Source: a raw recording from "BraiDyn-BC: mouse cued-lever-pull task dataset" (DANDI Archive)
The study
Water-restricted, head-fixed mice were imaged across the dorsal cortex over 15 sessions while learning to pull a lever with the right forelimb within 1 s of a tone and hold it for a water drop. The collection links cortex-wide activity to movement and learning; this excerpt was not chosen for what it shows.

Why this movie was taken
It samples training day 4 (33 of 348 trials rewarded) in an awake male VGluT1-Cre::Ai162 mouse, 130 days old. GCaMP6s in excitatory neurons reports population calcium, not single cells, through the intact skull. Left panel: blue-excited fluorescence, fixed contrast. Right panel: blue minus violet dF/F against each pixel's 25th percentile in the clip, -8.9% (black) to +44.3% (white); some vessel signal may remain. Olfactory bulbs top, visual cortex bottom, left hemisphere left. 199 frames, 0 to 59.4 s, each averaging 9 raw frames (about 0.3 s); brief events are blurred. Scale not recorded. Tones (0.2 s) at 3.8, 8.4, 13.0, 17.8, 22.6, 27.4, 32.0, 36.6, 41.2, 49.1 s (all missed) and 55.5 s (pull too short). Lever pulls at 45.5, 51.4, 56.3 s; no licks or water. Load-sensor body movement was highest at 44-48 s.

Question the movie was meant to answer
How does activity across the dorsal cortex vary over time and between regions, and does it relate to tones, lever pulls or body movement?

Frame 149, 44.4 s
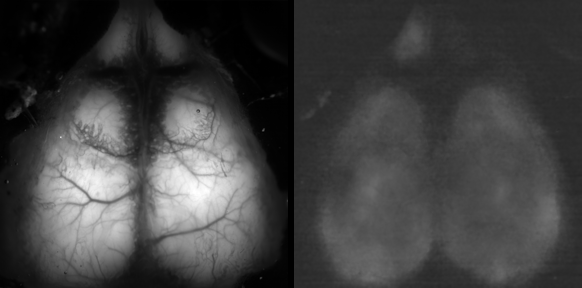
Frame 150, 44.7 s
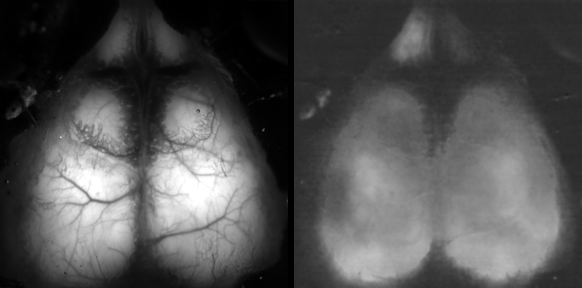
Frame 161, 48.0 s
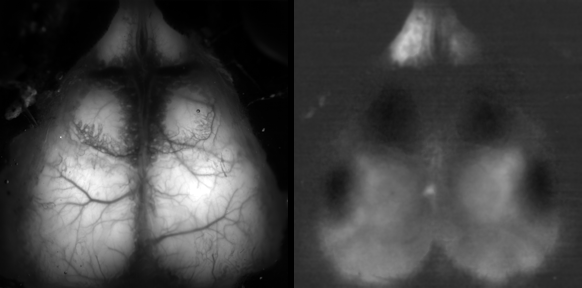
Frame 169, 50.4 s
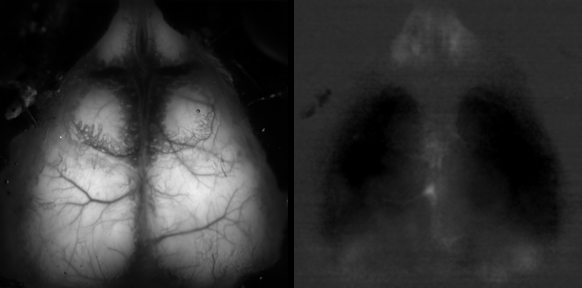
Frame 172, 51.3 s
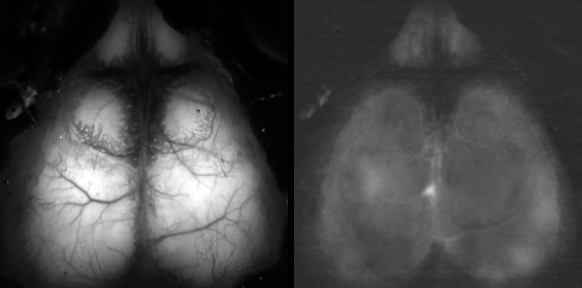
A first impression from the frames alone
The movement bout may mark a lasting brain-state switch, after which the medial frontal-posterolateral state is no longer identified. Seen: the notes list medial frontal-posterolateral coactivity at 0.0, 7.5, 11.1, 18.6, 30.6, 39.6 and 43.2 s. None is listed from 44.7 to 59.4 s, longer than the largest earlier listed gap (about 12 s). In the same period the bulbs stay above baseline in nearly every frame shown, even when cortex is quiet (50.4, 54.3, 57.0 s), and all three lever pulls occur. Known: arousal transitions reorganise cortex-wide activity for many seconds. Inference: the first 44 s may be a disengaged or drowsy state with large synchronous swings, and the bout a shift to an engaged state in which the mouse begins to pull. If so, the earlier 'default-mode-like' state could be partly low-arousal activity. One transition in one clip, so this is only a lead.

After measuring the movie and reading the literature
Quiet-time cortex pattern weakens with movement, then returns
In a one-minute recording of one mouse, a front-and-side pattern of brain activity seen mostly while the animal was still became rare around a burst of movement and reappeared about 12 seconds later, so a lasting switch is not shown.

What cannot be tested comes first: a lasting switch needs quiet time after several large bouts, with pupil or face data. This clip has one large bout and one quiet 2-s bin after it, and the five other movies have no comparable sequence. The movement relation reaches significance in 0 of 5 of them. The claims below cover one clip.

While this mouse sat still, its dorsal cortex repeatedly entered a symmetrical state in which medial frontal cortex and a posterolateral patch were active together. A template confirms 7 of 7 times the reader listed. After the 44-48 s bout the pattern is scarce: 20% of frames before, 1 of 37 from 48.6 s.

It is not absent. At 55.8-56.4 s it returns (peak r=0.60). Templates from frames at 39.6, 11.1 and 7.5 s, all counted or adjoining the reader's list, match that moment at 0.80, 0.76 and 0.73; the two most focal templates do not (at most 0.44). The return is broad and coincides with a pull, so it may be a mixed event. Independent templates show less loss: 13.5% (same mouse, day 1) and 29.7% (another mouse) of post-bout frames exceed a threshold that 20% exceed before.

A smaller bout at 24-28 s was also followed by a gap (21.3-30.6 s), then full recovery. Mean score was below zero in 8 of 10 moving bins against 4 of 17 early quiet bins. The relation to movement holds before 44 s (rho -0.65, p 0.045), in blue light alone and with the other mouse's template; with the day 1 template it does not reach significance there (p 0.091). Low scores also occur without movement, and the 56 s peak falls in a moving bin.

Large cortex-wide swings did not end (SD 3.2-3.8 in 15-44 s, 4.1 after). The bulb rise is real in uncorrected blue, but bulbs also rose at earlier movements; the left is back near baseline by 59.4 s, the right is not. The source paper says bulb traces follow pupil dilation; arousal here is inference.

Processing could contribute. Baseline choice and violet subtraction change the size of the return and may exaggerate the loss. Averaging over 0.3 s may blur brief events, and a 59 s excerpt may simply stop before recovery.

The nearest opened paper, PMC10592480, already shows movement and post-movement arousal reshaping cortical states. What remains is a minor case: this pattern is scarcer with movement in one clip.

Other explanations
1. Lasting switch to an engaged state (about 12%). For: 12.6 s gap; all 3 pulls after 44 s; right bulb raised to the end; focal templates never exceed 0.44 after the bout. Against: return at 55.8-56.4 s; independent templates at 13.5% and 29.7% against 20% before; recovery after the smaller bout; left bulb back to baseline; swings not reduced. Only about 11 s were observed after the bout, mostly moving.

2. Blood-flow correction, baseline or template choice (about 8% as the whole explanation). For: implied violet rises about 4-6% in medial frontal and 4% in posterolateral regions and is subtracted; with a pre-bout baseline the return peaks at 0.50, with a separate post-bout baseline 0.56 at 57.3 s, with clip-mean-centred blue 0.45; independent templates show less loss. Against: scarcity also in blue alone (18% to 2.7%). It may exaggerate the loss.

3. Chance clustering in a bursty signal (about 5%). For: one clip, few bouts, no significant replication. Against: movement relation before 44 s.

4. The 56 s event is a tone/pull response, not the same state. Of 3 pulls, 1 shows r>0.5 within 0.6 s (-0.38, 0.18, 0.57). Of 11 tones, 4 show r>=0.5 within 1.2 s, against a high background rate, so no tone link is shown. Cannot be excluded for this event.

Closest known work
Nearest: PMC10592480 (passages opened). Wide-field neuronal and hemodynamic mapping in mice: locomotion, initial rest and sustained rest have distinct cortical correlation states; anterior lateral frontal activity is variable at rest and quietens with locomotion; rest in the first 10 s after running is a higher-arousal state than rest 40-50 s later. Same: movement alters a resting cortical state and after-effects last seconds. Differs: running not a lever task, correlation maps not one spatial template, lateral not medial frontal. Left as new: only that this particular medial frontal-posterolateral pattern is scarcer with body movement in one lever-task clip.

PMC13345138 (passages opened): rest and movement change occurrence and dwell of cortical co-activation patterns, including default mode areas; voltage indicator.
PMC7758730 (passages opened): engagement linked to global loss of 3-6 Hz fluctuations, only partly explained by pupil; that band cannot be measured at 0.3 s per frame.
PMC10120783 (passages opened): locomotion broadly lowers functional connectivity relative to rest; M2 connectivity changes at start and stop.
PMC9671502 (passages opened): cortex-wide activity precedes self-initiated lever pulls by seconds; not state loss.
PMC3220684 (search abstract only): default-mode-like network in awake rodents by fMRI.

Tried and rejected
Single 0.0 s template: too broad, matches bout onset and 52 s activity. Regression on implied violet: median slope about 0, so in effect mean-centred blue; return peaks at only 0.32 there, which counts against the return but is not an independent correction. Lagged movement: strongest at lag 0, weaker one bin later (-0.53 whole clip, -0.25 before 44 s), near zero at two bins. Cross-mouse templates rest on image registration (r 0.96 between mice, 0.996 within mouse), so low scores in other mice are not proof of absence. Scores differ slightly between calls because masks differ.

